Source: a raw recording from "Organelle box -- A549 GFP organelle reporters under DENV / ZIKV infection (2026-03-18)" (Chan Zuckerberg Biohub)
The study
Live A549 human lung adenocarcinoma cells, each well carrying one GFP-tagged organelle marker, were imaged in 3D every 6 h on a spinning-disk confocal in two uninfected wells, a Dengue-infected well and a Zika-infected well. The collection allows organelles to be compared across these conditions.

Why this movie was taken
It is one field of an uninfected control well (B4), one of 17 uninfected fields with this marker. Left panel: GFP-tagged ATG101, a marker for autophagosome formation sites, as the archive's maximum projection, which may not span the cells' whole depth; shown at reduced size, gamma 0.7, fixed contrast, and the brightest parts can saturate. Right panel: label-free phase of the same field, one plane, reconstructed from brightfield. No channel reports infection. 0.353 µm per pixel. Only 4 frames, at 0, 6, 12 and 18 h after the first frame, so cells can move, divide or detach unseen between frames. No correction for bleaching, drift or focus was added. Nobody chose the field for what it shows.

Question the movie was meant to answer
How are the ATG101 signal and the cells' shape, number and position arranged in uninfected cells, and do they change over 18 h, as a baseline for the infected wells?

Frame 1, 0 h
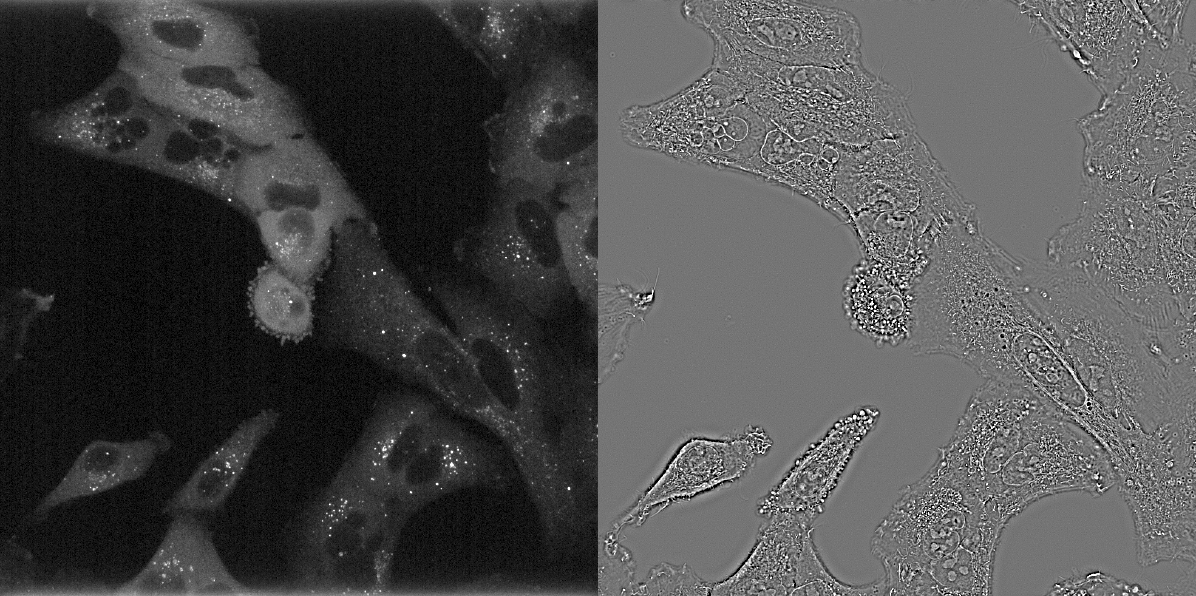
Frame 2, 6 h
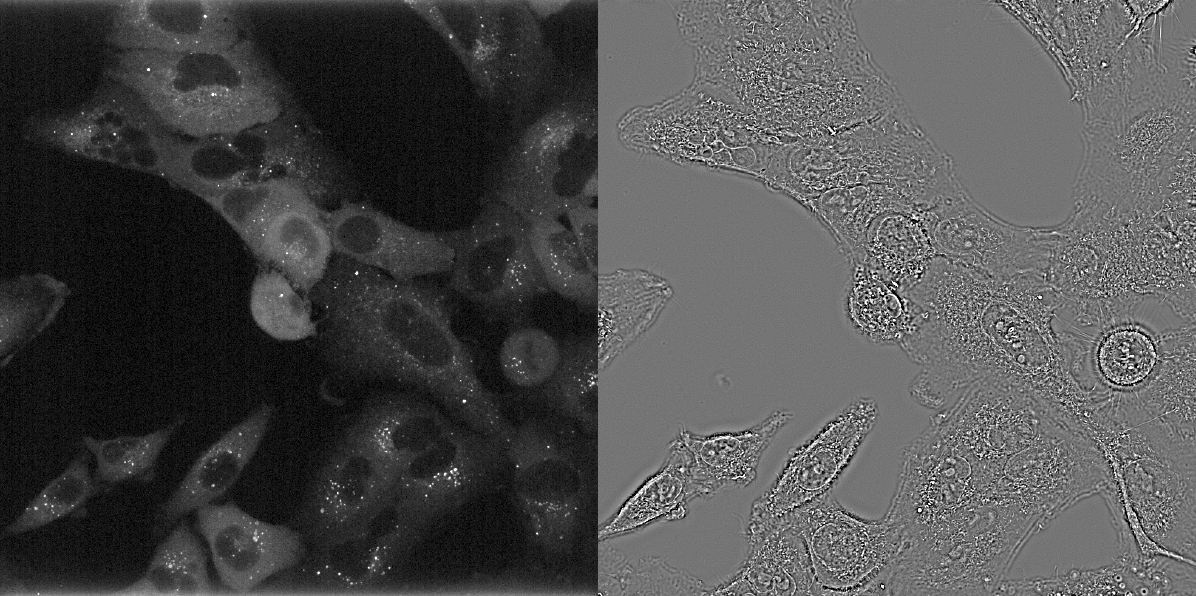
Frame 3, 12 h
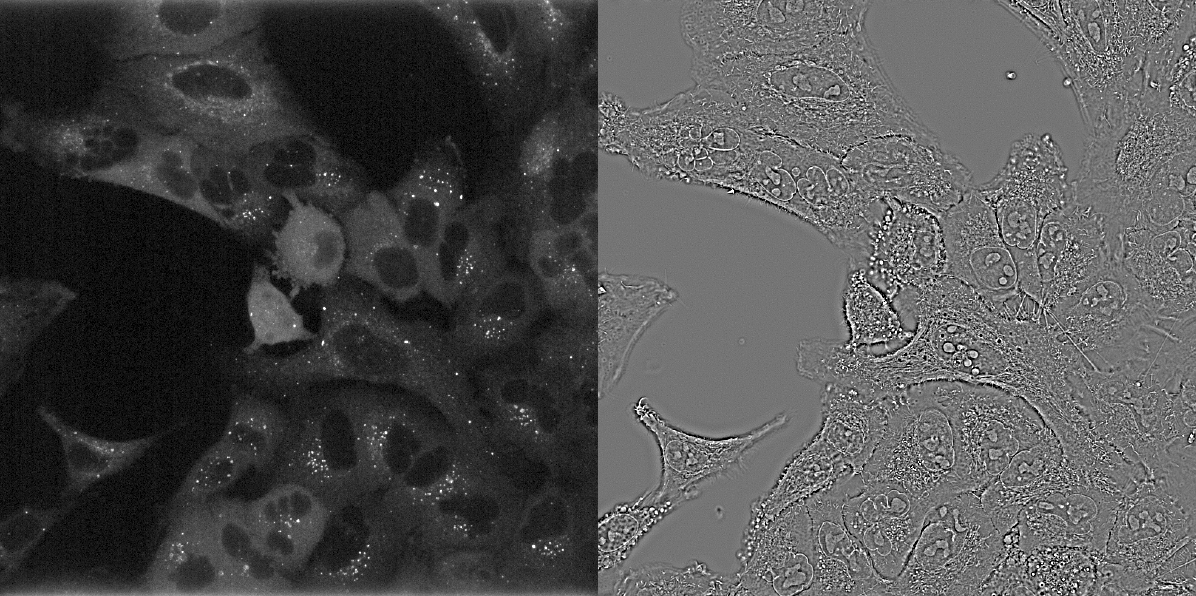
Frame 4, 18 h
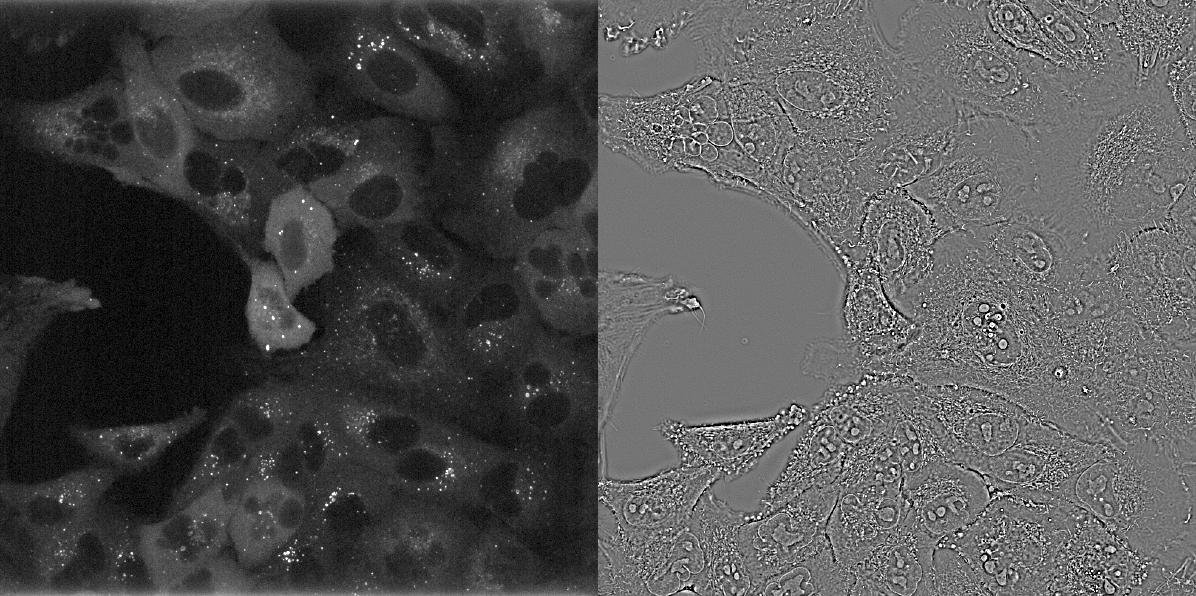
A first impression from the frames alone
ATG101 puncta persist, gathered on one side, in a probable mitotic cell, and a single puncta cluster lies beside the paired nuclei later. Frames: the round cell at 6 h has diffuse ATG101 with a faint central dark band and a small group of puncta on one side only. At 12 h two close nuclei near its former site share one visible cluster. Inference: puncta may survive mitosis as stable assemblies and be inherited unequally, giving a ready source of cell-to-cell variation in this control. Identity of the 12 h cells is not tracked, and they may be one binucleate cell.

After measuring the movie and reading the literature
One-sided ATG101 spots in a dividing cell
One dividing lung cancer cell carried six bright spots in the ATG101 channel, all on one side of its chromosomes, but a single picture cannot show that such spots last through division or pass unequally to daughter cells, and it is not known whether they are autophagosome formation sites at all.

The claim needs tests this movie cannot supply: following puncta through division, an untagged control and a second marker. It has one still of one metaphase-type cell.

That still is real. At 6 h a round cell about 20 µm across has a dark band in GFP and a plate in phase. Six of six strong puncta lie on one side, well above noise, packed more tightly than random placement gives (p about 0.0005 to 0.0007) and than in 8 of 8 interphase or paired-nuclei windows, although those cells are larger. The one-sidedness is no extra finding: the same cluster placed at random off the plate is wholly on one side in 89% of trials. Fewer puncta at metaphase is not shown either, since density is 2.6 against 2.4 to 3.8 per 1,000 px.

At 12 h two nuclei near the site share one cluster, and the arrangement is similar at 18 h. No border or track shows whether these are daughters or a binucleate cell, so unequal inheritance is not supported.

In five other movies the one-sided cluster repeated in none. Of five other single round or banded cells, some of uncertain mitotic state, three held a strong punctum and two held none; a presumed daughter pair held 5 and 11, which an equal split allows (p = 0.21) without proving it.

What the puncta are is open. Contrast hardly follows diffuse GFP (rho 0.07, 0.02, -0.01), though at the lowest cut-off the dependence is significant and the dimmest bin is lower. Injected spots that scaled with diffuse signal gave 0.35 to 0.47, so the test works. Lysosomal or autofluorescent granules, stable assemblies and saturable initiation sites all fit. ATG13's 3-minute stay and mitotic repression of initiation argue against fresh sites; reported mitotic flux argues the other way.

The maximum projection may miss part of a rounded cell's depth and hide puncta on either side, so counts and sidedness are provisional. It could not create puncta well above noise. Regions were chosen by hand.

The record reports none of this and has no paper. The nearest paper I opened is PMC7138195; asymmetric inheritance of LC3B and LAMP1 organelles in T cells and of lysosomes in neural stem cells is known. What remains is one ATG101-channel example. Verdict: the picture is right, and the inheritance reading is untested and unsupported.

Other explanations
Identity of the puncta (exclusive):
1. Autofluorescent or GFP-retaining lysosomal granules, about 40%. For: brightness nearly independent of diffuse GFP, juxtanuclear clusters. Against: no untagged control; autofluorescence in these cells was not established by the search.
2. Stable ATG101/FIP200 assemblies, about 30%. For: also fits the brightness test. Against: no time series, and few strong puncta in several round cells.
3. True short-lived initiation sites, about 30%. For: the channel is GFP-ATG101, saturable sites fit the brightness test, density is not clearly reduced, and mitotic flux is argued for. Against: omegasome markers fall in mitosis.
Regulated unequal inheritance, about 2%. For: 6 to 0 in one cell. Against: 89% one-sided by geometry; presumed daughters 5 and 11 (p = 0.21, which does not exclude a bias); not repeated.
12 h pair: binucleate cell or two daughters, about even. For binucleate: no border, nuclei adjacent to 18 h. For daughters: the pair appears near the site of the mitotic cell.
Projection: see rejected artefacts; depth missed by the projection in a rounded cell could have hidden puncta on either side, so the count and the one-sidedness are lower-bound and provisional. Noise, saturation and repeated frames do not explain the six puncta.

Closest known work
Nearest opened: PMC7138195: ATG13 and WIPI2 markers show initiation repressed in mitosis and restored after; ATG13 lasts about 3 min per site. Same: ULK-complex marker in mitosis. Differs: ATG101 and spatial partition not treated. Its primary paper PMC6964153 could not be opened. What is left as new is only a single-cell ATG101-channel example with clustered puncta.
PMC5129964 (passages): LC3 puncta reduced but present in mitosis, with active flux. Differs: LC3; one-sidedness not in the passages read.
PMC7282624 (passages): CDK1 phosphorylates ULK1 and ATG13; ATG101 shows no mobility shift; mitotic autophagy promoted. Differs: partition not in the passages read.
PMC13753999 (passages): LC3B and LAMP1 organelles asymmetrically inherited in human CD8 T cells. Differs: cell type, marker, quantified pairs.
PMC8836802 (passages): asymmetric lysosome inheritance in human neural stem cells; relevant if the puncta are lysosomal.
PMC8143212 (abstract only): ATG13 translocation dynamics; abstract does not treat mitosis.

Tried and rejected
Noise and saturation as the source of the six puncta: rejected. One-sidedness as evidence beyond clustering: rejected (89% by geometry). Generality: not supported. Assigning 12 h puncta to one nucleus: abandoned; no border, and nuclear thresholds merged with dark gaps. A reduced number of puncta at metaphase: dropped; per area it is not clearly lower. Brightness test checked with injected spots. Not run because the data lack it: continuous tracking, untagged control, FIP200 or LAMP1 co-label, 3D stacks. Regions were placed by hand.

